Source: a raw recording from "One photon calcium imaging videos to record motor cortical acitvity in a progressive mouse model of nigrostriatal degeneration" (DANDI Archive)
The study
MitoPark mice gradually lose nigrostriatal dopamine neurons. The authors imaged primary motor cortex (M1) repeatedly at several ages in MitoPark and control mice during a reach-to-grasp task.

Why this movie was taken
It is one of many sessions in that collection, not chosen for its content and possibly uneventful. MitoPark mouse ncb1940, 18 weeks, freely moving; no reach times given. M1 opposite the dominant paw received AAV9-CaMKII-GCaMP6f (excitatory neurons; brighter as calcium rises with firing). The cells are listed as layer 5 corticospinal, seen from the side through a prism lens with a head-mounted one-photon microscope at 20 Hz. Left: fluorescence with out-of-focus glow, fixed contrast; vessels look dark. Right: same field, local dF/F minus its 25 px blur, zeroed at each pixel's 25th percentile, -0.6% (black) to +7.3% (white); active neurons flash bright, but vessel edges can show with motion or width changes. Field-wide changes are removed there. Seven raw frames are averaged per frame (0.35 s), hiding faster events. The clip covers 0 to 59.45 s, raw frames 18529-19725 of 25439. No motion or bleaching correction here; scale not recorded; view may be rotated or mirrored.

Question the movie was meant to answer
Which M1 cells are active in this session, when and where, and how does activity compare across ages and with controls?

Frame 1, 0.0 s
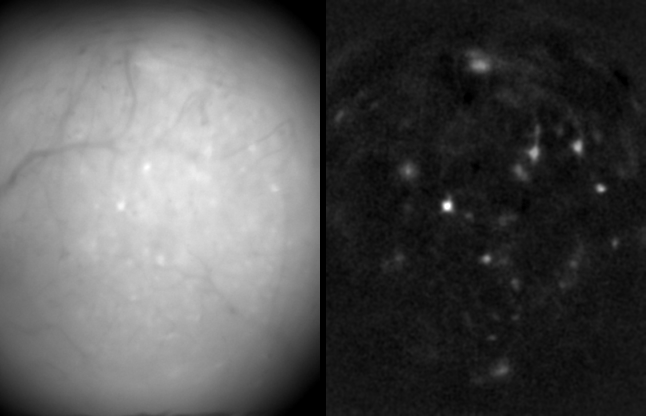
The system is the output layer of mouse M1: layer 5 pyramidal neurons, listed here as corticospinal, whose axons carry commands toward spinal circuits for reaching and grasping. The vector labels excitatory neurons generally, so layer and target rest on that listing, not on anything visible here. Each soma sums input from its basal dendrites and from an apical dendrite that climbs toward the pia. When the cell fires, calcium enters through voltage-gated channels and GCaMP6f brightens, decaying over a few hundred milliseconds or longer after bursts. Dopamine normally tunes excitability in this circuit, directly and through the basal ganglia (PMC8525657). MitoPark mice lose that supply gradually, so the experiment asks how M1 firing changes with age.

At this moment activity is sparse. About half a dozen compact somata stand above their own baselines, one strongly, while most of the tissue stays quiet. One active neuron also shows calcium in a thin, straight process, probably its apical dendrite, which would place the pia toward the top of this side-on view. Broader, softer patches are probably active cells out of focus. Another soma is bright in raw fluorescence yet silent in dF/F, so it has high resting signal rather than a current transient. Branching vessels supply the field. Without reach times, this firing cannot be tied to a movement.

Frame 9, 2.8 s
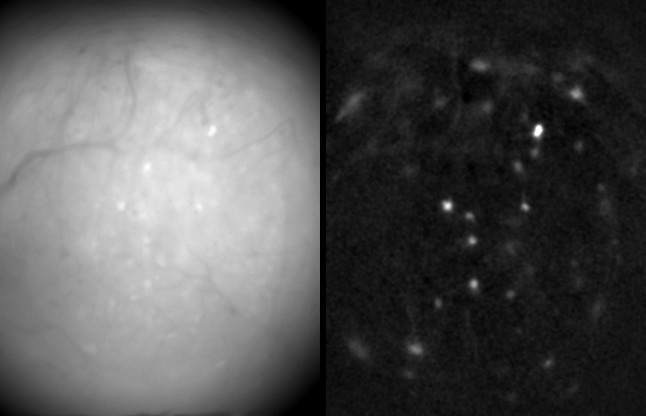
The active set of neurons turns over within three seconds, with cells firing in staggered bouts rather than one shared burst. The soma with the lit process fades, as do two cells near it, while a compact soma lying along that process's line brightens from about 1.4 s to become the strongest by 2.8 s, bright in raw fluorescence too. Some of the supposed dendrite's signal may therefore have belonged to this neighbour. A deeper cell rises near 1.0 s, peaks by 1.7 s and is already falling, as expected when a short burst ends and calcium is pumped out.

The cell that was strongest at the start peaks near 0.7 s and then declines steadily, though it is still one of the brightest at 2.8 s. That is too slow for GCaMP6f decay after one short burst, so it probably kept firing at a falling rate. Several other somata join late, one with a faint process running toward the putative pia, modestly supporting that orientation. This staggering could reflect different inputs during ongoing behaviour, but the order alone does not show that one cell drives another.

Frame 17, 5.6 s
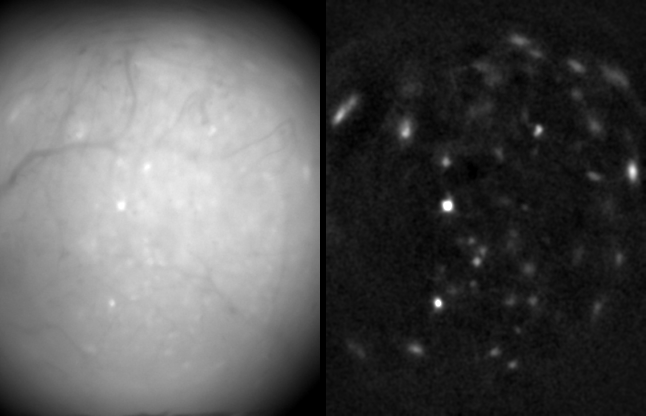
Firing passes to a partly new set of M1 neurons, while some cells carry on across the change. The compact soma that dominated at 2.8 s dims gradually but is still above baseline at 5.6 s. That is slow for GCaMP6f after one short burst, so it probably kept firing at a falling rate. The mid-field neuron that was strongest at 0 s sags until about 4.5 s, then climbs steeply from 4.9 s to become one of the strongest again, which suggests a second burst before its calcium had fully cleared. A deeper cell (taking the pia as up) rises by 3.8 s and holds, pointing to sustained firing.

Others are briefer: one peaks near 3.8 s, another near 4.5–4.9 s, and both then fade. A blurred cell beside the large vessel and one at the field's edge also rise and stay high; the vessels hold still, so tissue motion is an unlikely cause. These cells probably receive different mixes of input, though shared drive with different latencies would also fit.

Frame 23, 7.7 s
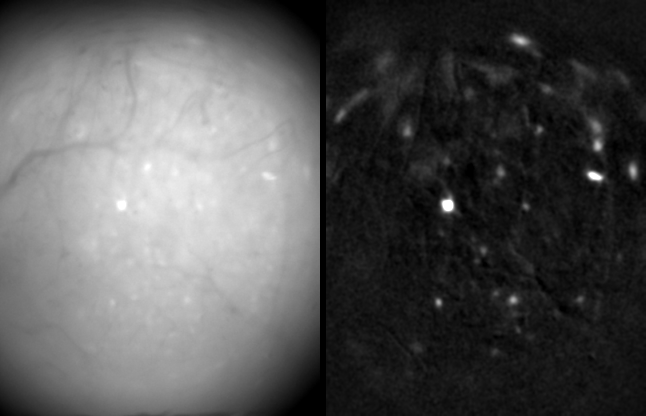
The neuron that restarted near 4.9 s is now firing persistently. Its soma stays at the top of the dF/F scale through 7.7 s and grows brighter in raw fluorescence until about 7.3 s, so repeated spiking is probably bringing calcium in faster than pumps clear it. A faint process extends from it toward the putative pia, probably its apical dendrite, which supports the proposed orientation.

Around it the active set keeps changing. A cell near one side of the field (which side is medial is not recorded, so call it the flank) climbs from faint at 5.6 s to very bright by 6.6 s and holds, implying a sustained burst. Another, closer to mid-field, rises by 6.3 s, peaks around 6.6–7.0 s and then fades, as after a shorter one. The deeper cell that was bright at 5.6 s and a small cluster above it both decline, so their firing has probably slowed or stopped.

At 7.7 s paired light and dark vessel edges suggest a slight tissue shift, perhaps as the mouse moved. Faint new patches there are doubtful, though a compact soma appearing above the flank cell is probably active.

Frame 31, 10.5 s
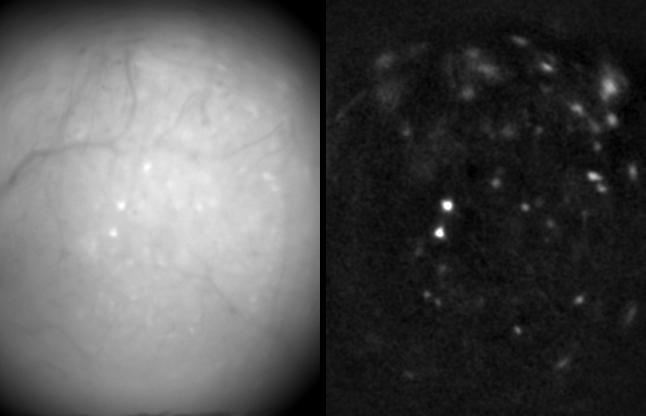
A pyramidal neuron just below the persistent one fires a strong burst, lighting its dendrites as well as its soma. It is faint at 8.0 s and at the top of the dF/F scale by 8.7 s, with a triangular soma, a process rising toward the persistent cell and finer ones splaying downward. This pyramidal outline strongly supports the pia being upward. Spikes travelling back into dendrites, opening their calcium channels, probably produce it. The processes fade by 10.5 s while the soma stays bright. Relative to its own peak, the rising process has fallen to roughly 40% when the soma is still near 80%, so its signal really declines faster and is not simply dropping below detection. Thin dendrites may clear calcium sooner, and in visual-cortex layer 5 cells somatic transients are also slower than dendritic ones (PMC6974354); spikes later in the burst may also invade the dendrite less.

The persistent neuron dims in raw fluorescence, so its firing has probably eased. The flank cell also declines; a small neighbour lights beside it by 10.5 s. Several superficial sources on that flank, some blurred, rise by 10.1 s. The vessel-edge artefact has gone by 8.0 s, yet the compact soma above the flank cell remains through 9.4 s before fading, confirming real activity.

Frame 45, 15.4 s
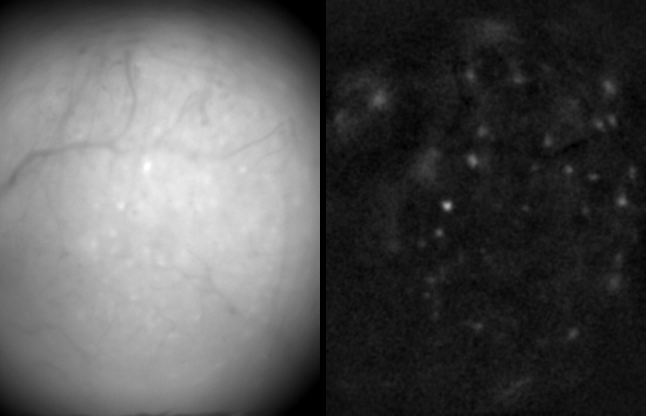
Activity in this part of M1 ebbs as the strongest bursts run down and only weaker, scattered ones replace them. The neuron below the persistent cell stays at the top of the dF/F scale until about 11.5 s, though its raw signal is already falling, and is weak by 15.4 s, so its firing has probably stopped or nearly so. The persistent neuron sags to its own low near 12.6 s, then jumps back to the top of the scale at 12.9 s and fades only after 13.6 s. A fresh burst probably topped up its calcium, so these two adjacent cells differ in when their firing ended more than in how fast they clear calcium. The flank pair and the superficial sources on that side also fade.

Replacements are mostly brief: a deeper cell peaks around 12.6 s, and a triangular superficial soma lights abruptly at 14.3 s, then dims as a cell overlapping the superficial side of the bright-resting spot rises.

Tissue movement from 11.9 to 12.9 s outlines vessels, making weak flashes there doubtful. The lull could mark a behavioural change, but it cannot be attributed to dopamine loss.

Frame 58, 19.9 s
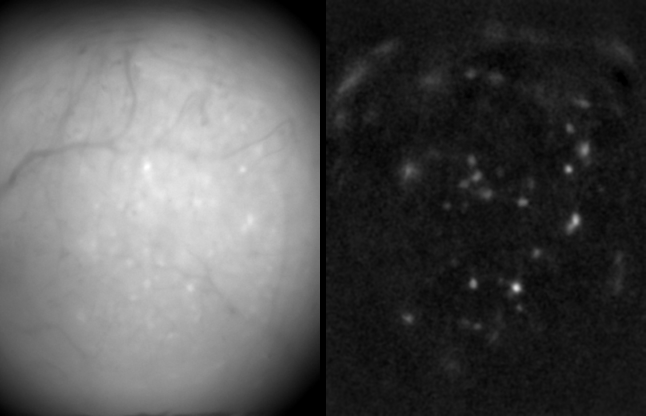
The lull ends as several neurons burst within about two seconds and activity then spreads to weaker cells. The cell overlapping the superficial side of the bright-resting spot rises by 16.1 s, peaks around 16.8–17.5 s and is weak by 19.2 s. Its signal is centred more than half a soma width from the resting spot's own peak, so it is probably a touching neighbour rather than the high-resting soma itself. A thin process runs from it toward the putative pia, probably its apical dendrite carrying calcium from back-propagating spikes. A compact source far along that line brightens slightly earlier and fades sooner, so it is probably another neuron, although a dendritic hot spot is possible.

A deep soma bursts over 16.1–17.5 s. Two touching sources on one flank, probably neighbouring neurons, climb to a peak at 17.5 s, sag, and are rising again by 19.9 s, implying repeated spiking. From 18.5 s, small mid-field somata join, then a deeper group, one of which becomes one of the strongest at 19.9 s. The close onsets could mean shared drive, though chance overlap is hard to exclude among this many cells; the staggered endings suggest cell-specific firing. Curved bands at the rim probably reflect tissue movement.

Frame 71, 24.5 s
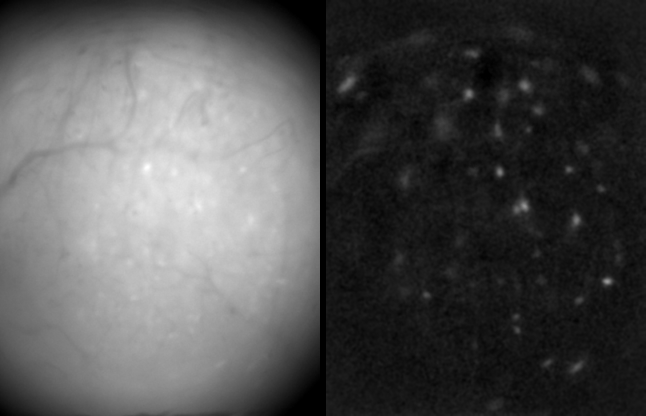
Activity moves on again: the flank bursts peak and run down, then firing shifts to one mid-field neuron and to scattered superficial and deeper cells. The touching pair on the flank does not simply coast from its 17.5 s peak but surges again at 20.6 s, together with a source above it, so a renewed burst probably added calcium before the first had cleared. Its lower lobe then fades more than the upper, modestly supporting two neurons.

A deeper soma flares around 21.0 s and is nearly spent by 24 s, a short burst. The small mid-field group fades by 21.3 s. A mid-field soma, silent then, is near the top of the dF/F scale by 22.4 s and brightens in raw fluorescence too. It declines over about two seconds, probably because spiking tapered off. Superficial sources join from 23.1 s, one with a short thin process that could be a dendrite or a second cell. By 24.5 s a mid-field pair and a deep soma on the flank are active. This looks like successive recruitment, perhaps following changing behavioural input. Changing rim bands suggest tissue shift, so blurred edge sources remain doubtful.

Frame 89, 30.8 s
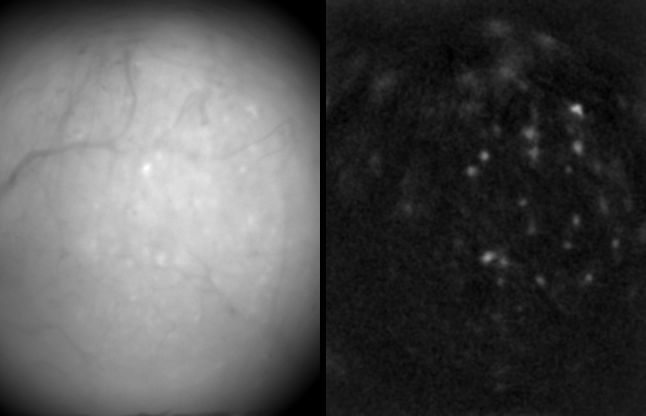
A strong burst in a few mid-field neurons runs down over about four seconds, and firing then passes to other cells. One member of the mid-field pair active at 24.5 s reaches the top of the dF/F scale by 25.5 s. A cell overlapping the bright-resting spot and a compact source just superficial and to one side of it join then and peak near 26.6 s. Both stand out in raw fluorescence too. The cell on the resting spot is centred about one soma width deeper than the neighbour that fired near 17 s, so these are probably two neurons; this one may be the high-resting soma itself. The compact source outshines it throughout the burst and lies off the line of the earlier process, so it is probably a separate neuron too, newly active.

The pair member fades faster than these two, which remain above baseline at 30.8 s, so their spiking probably tapered off later.

By 30.8 s two superficial somata near the flank and a deeper mid-field cell are active, along with two vertically aligned sources with a faint process, perhaps one cell and its dendrite. Streaks from 27.6 to 29.7 s indicate tissue movement, leaving a flash on the deep oblique vessel at 28.7 s doubtful.

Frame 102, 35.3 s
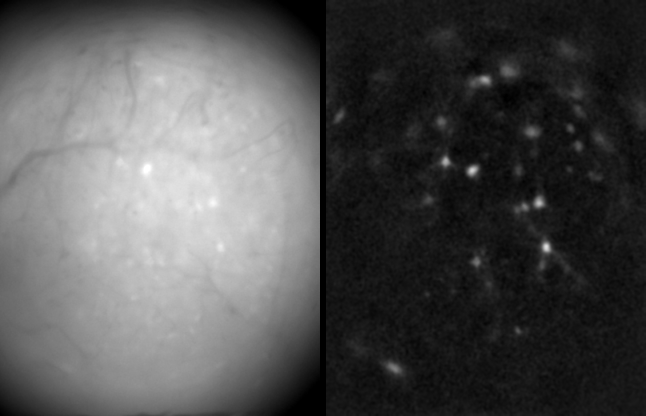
One mid-field neuron dominates with a sustained burst, then several others start firing. The cell at the bright-resting spot rises by 31.5 s, saturates the dF/F display from about 32.2 to 33.6 s, and is still clearly active at 35.3 s, so its spiking probably tapered off gradually. Its small superficial neighbour fades meanwhile, supporting separate neurons.

Deeper, two adjacent cells peak near 31.5 s and another near 32.2 s, and all fade by 33.9 s, consistent with shorter bursts. Of the two vertically aligned sources, the upper strengthens by 33.9 s while the lower weakens, so two neurons now seems likelier than a cell and its dendrite.

By 35.3 s a mid-field pyramidal neuron, faint at 34.6 s, lights its soma, one process toward the putative pia and two splaying deeper. Back-propagating spikes have probably opened calcium channels across its dendrites, perhaps as in the similar cell near 9 s. The tissue is still at this moment, so the branches are not a motion effect. Cells just above it and toward the opposite side of the field brighten too, which could be shared drive or coincidence.

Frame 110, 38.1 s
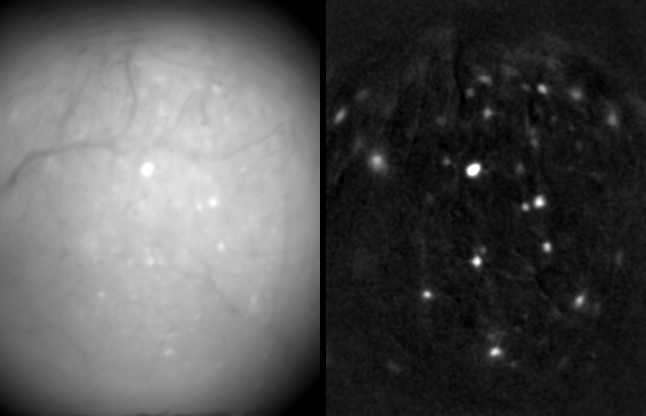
Sustained firing in mid-field neurons now overlaps with a deeper group that joins within about a second. The neuron with lit dendrites peaks around 36.0 s; its deeper processes fade by 36.7 s, while the soma and a stub toward the putative pia last longer. Even that stub drops to about a quarter of its peak by 37.4 s, when the soma keeps about 60%, so the dendrite-before-soma fading seen near 10 s is repeated and is not only weak signal falling below detection. The cell just superficial to it climbs more slowly and holds a plateau from about 36.4 to 37.8 s.

The cell at the bright-resting spot sags until 36.4 s, then climbs back to saturation by 37.4 s and brightens in raw fluorescence, so renewed spiking probably added calcium before the earlier load cleared. Below, one of two touching sources reignites from 37.8 s as its neighbour fades, favouring two neurons.

Three deep somata rise by 37.8–38.1 s, which could be shared drive or coincidence. Tissue movement outlines vessels from 37.1 s, but these compact cells also brighten in raw fluorescence, supporting real activity.

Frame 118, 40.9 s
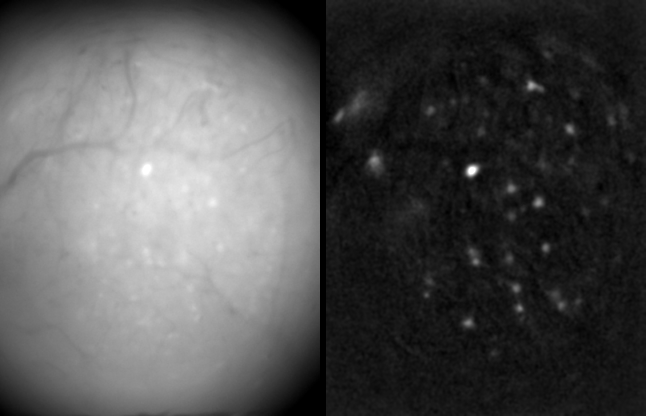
The near-synchronous deep burst proves short, and weaker firing passes to other neurons while the cell at the bright-resting spot keeps spiking. The deep somata that joined near 38 s peak around 38.1–38.5 s, then fall together. The deepest is weak by 39.9 s, as expected when a brief burst ends and calcium is cleared. The resting-spot cell stays saturated until 40.6 s and shrinks only slightly by 40.9 s. That is too long for decay alone, so spiking probably continues, though clipping hides its true course.

Below it, the reignited member of the touching pair fades as an elongated source just superficial to it rises from 39.5 s. This is not the neighbour that was bright near 36–37 s, which lay on the other side and has gone dark, so it is probably a third neuron in a tight cluster. A thin, curved process climbs from it at 39.9–40.6 s, probably its apical dendrite.

Another deep cell rises from 39.2 s and holds through 40.6 s. By 40.9 s small mid-field and deeper sources join. Some match raw bright spots and are probably active cells, but slight tissue movement makes the faintest uncertain.

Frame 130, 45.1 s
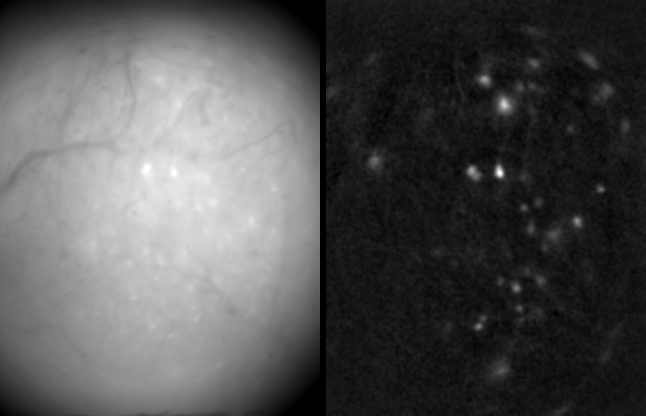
Firing shifts from the cell at the bright-resting spot to its close neighbours and then to superficial cells. That cell stays near saturation through 41.6 s and then weakens, so its long burst is probably tapering. From 42.3 s a second lobe appears on its deeper flank and persists, most likely a touching neuron that has started firing, since one soma fading would not add a lobe.

A separate neuron just beside them is faint at 42.3 s, clear by 43.0 s, eases by 44.4 s, then surges to become strongest at 45.1 s and brightens in raw fluorescence. It lies where the mid-field soma of 22 s fired and is probably the same cell. This suggests two bouts of spiking. A faint line rises from it toward the putative pia, probably its apical dendrite.

Deeper, one cell peaks near 41.6 s and another, with short processes, around 43.0–43.7 s; such offsets fit brief, cell-specific bursts. Two superficial sources rise from 43.7 s. The larger starts blurred and brightens sharply by 45.1 s, probably an active soma slightly out of focus. Dark-and-bright pairs near the rim suggest tissue movement, leaving edge sources doubtful.

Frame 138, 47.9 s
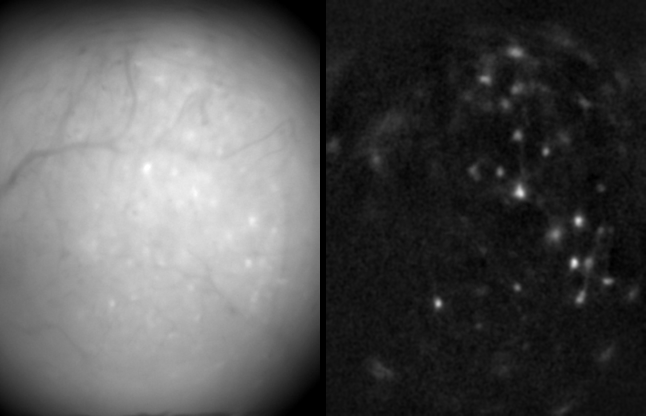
Firing leaves the mid-field neuron beside the bright-resting spot and passes to a pyramidal cell just deeper and to a group near one flank. The first neuron peaks near 45.5 s and is weak by 47.9 s, while a deep cell peaks around 46.2 s and a small mid-field one near 46.9 s, consistent with brief, separate bursts.

The pyramidal cell is barely visible at 46.9 s but has a bright triangular soma and a thin process toward the putative pia by 47.6 s, strengthening further by 47.9 s. Back-propagating spikes probably carry calcium into this apical dendrite. A compact source along its line had already begun to rise, so it is more likely a second neuron than a dendritic hot spot.

On the flank, one soma builds from 46.2 s and several neighbours join by 47.6 s, which could be partly shared drive. An oblique process connects some of these sources, probably a dendrite, though tissue movement could contribute. A separate deep soma climbs from 46.5 s, at the site of the deep cell that held near 4–6 s, and also brightens in raw fluorescence, supporting real activity.

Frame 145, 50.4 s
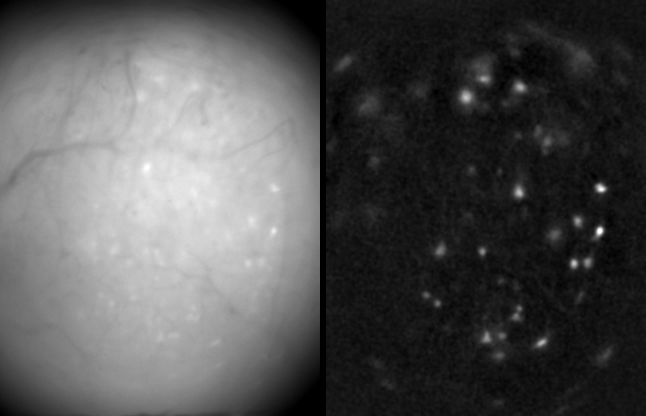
Firing spreads along the flank and then to a deep group as the pyramidal cell's burst runs down, and more neurons are active together than at any earlier time: about 13 clear sources on average, against 5 to 9 before. The pyramidal cell peaks around 48.3–48.6 s, when calcium also fills its apical dendrite. The process then fades faster than the soma, which is still active at 50.4 s. The compact source on its line was already weakening as the dendrite brightened, supporting a separate neuron.

On the flank, the deepest soma and the oblique process fade together, so the process is probably its dendrite. The spot at its far end instead grows from 48.3 s to saturation by 50.0 s, making it a neuron in its own right. Another soma superficial to it joins from 49.7 s, and both brighten in raw fluorescence.

The earlier deep soma fades after 48.6 s. An elongated deep source rises from 49.0 s, and several small somata join by 50.0–50.4 s, the tightest cluster of deep onsets so far, perhaps through shared drive. Superficial somata peak around 49.0–49.7 s. The band at the rim probably reflects tissue movement.

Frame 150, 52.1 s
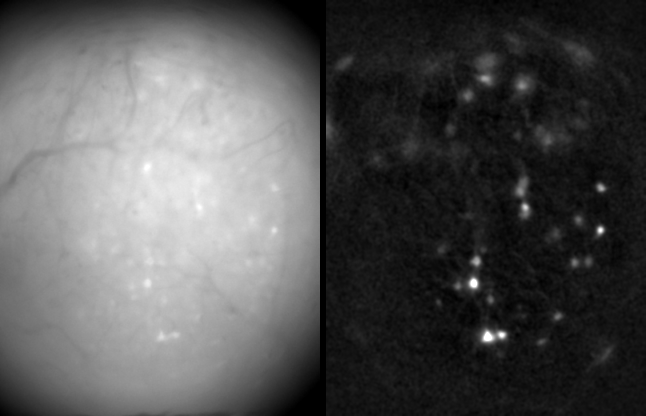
Firing splits within the deep group: two touching neurons keep firing while most of their companions fade, and another soma superficial to them ignites. The triangular deep soma strengthens steadily from 50.4 s and saturates by 51.8 s, along with its small neighbour. The elongated source and several small somata nearby weaken, so any shared drive near 50 s was followed by cell-specific firing.

The newly recruited soma is faint at 51.1 s and saturated by 51.8 s, also brightening in raw fluorescence. A dim streak rises from it toward the putative pia, probably its apical dendrite. A compact source on that line joins at 51.8 s; it sits where a neuron of the touching cluster fired alone near 38 s, so it is probably that second neuron rather than a dendritic hot spot.

Just deeper than the fading pyramidal cell, a triangular soma lights at 50.7 s and stays bright, probably a touching neuron starting its own burst. A lobe above the older cell at 52.1 s could be renewed dendritic calcium or another cell. Flank neurons decline slowly. Fine vessel-like texture at 52.1 s suggests tissue movement, leaving faint superficial patches doubtful.

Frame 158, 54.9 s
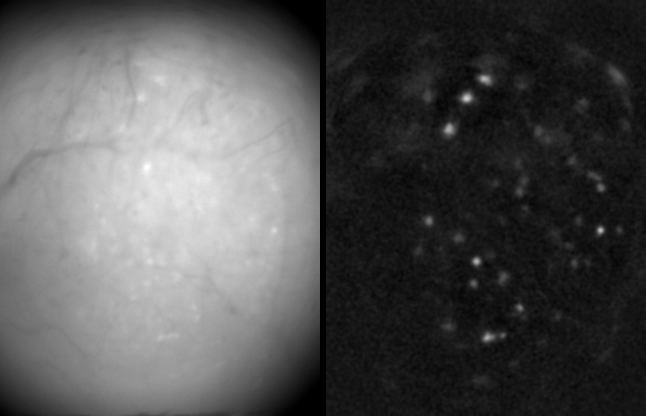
Firing drains out of the deep group and passes to a few superficial neurons, so overall activity becomes weaker and more scattered. The triangular deep soma stays saturated until about 53.5 s, with a faint line toward the putative pia at 52.5 s that may be its apical dendrite. It and its small neighbour then dim through 54.9 s, probably as spiking tapers off.

The soma recruited near 51.8 s is already fading by 53.2 s, while the compact source on its line brightens, peaks around 53.2–53.9 s and outlasts it. These opposing courses make that source a second neuron rather than a dendritic hot spot.

A soma on the opposite side of the field bursts briefly, peaking near 53.9 s. Two superficial somata, one of which had faded and one been only faint, rise and peak together at 54.6 s; the joint rise may be shared drive. A third beside them, bright since 52.5 s, is dimming then. The pyramidal cell and its touching neighbour nearly fall silent. Tissue movement outlines vessels at 53.2 s, but these compact sources persist beyond it.

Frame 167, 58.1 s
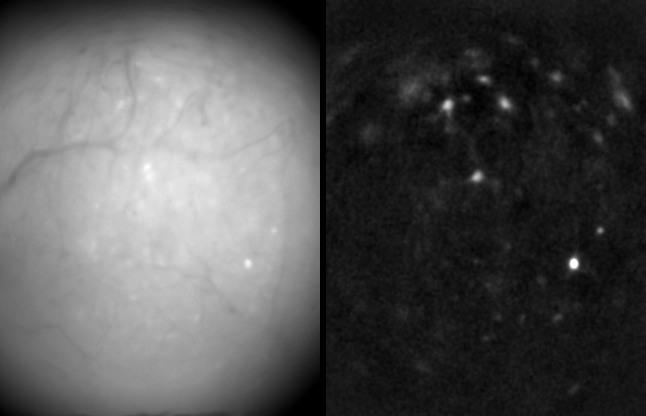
Firing concentrates in one flank neuron while the deep group falls almost silent, and superficial cells hand activity among themselves. The flank soma, at the site of the one that built up from 46 s, is faint at 55.3 s, bright by 56.0 s and saturated from 56.7 to 58.1 s, standing out in raw fluorescence too. Its calcium is probably sustained by repeated spiking, though clipping hides its course. The deep somata have mostly faded by 56.7 s, consistent with calcium clearance after bursts ended.

The two superficial somata that rose together near 54.6 s also fade together, which fits a brief shared drive. The third cell beside them, which was dimming then, surges instead, peaks near 55.6 s and stays strong until about 57.0 s, so its firing was its own. Another superficial neuron ignites at 56.7 s and peaks near 57.4 s.

By 58.1 s a mid-field pyramidal cell, faint at 57.4 s, lights a triangular soma, short basal stubs and a thin line toward the putative pia, probably its apical dendrite carrying back-propagating spikes. It lies just deeper than the bright-resting spot, where the extra lobe appeared near 42 s, which supports that lobe having been a touching neuron. Another superficial soma brightens too; its deeper tail overlaps an earlier active cell, so it may not be a dendrite. Blurred rim patches remain doubtful.

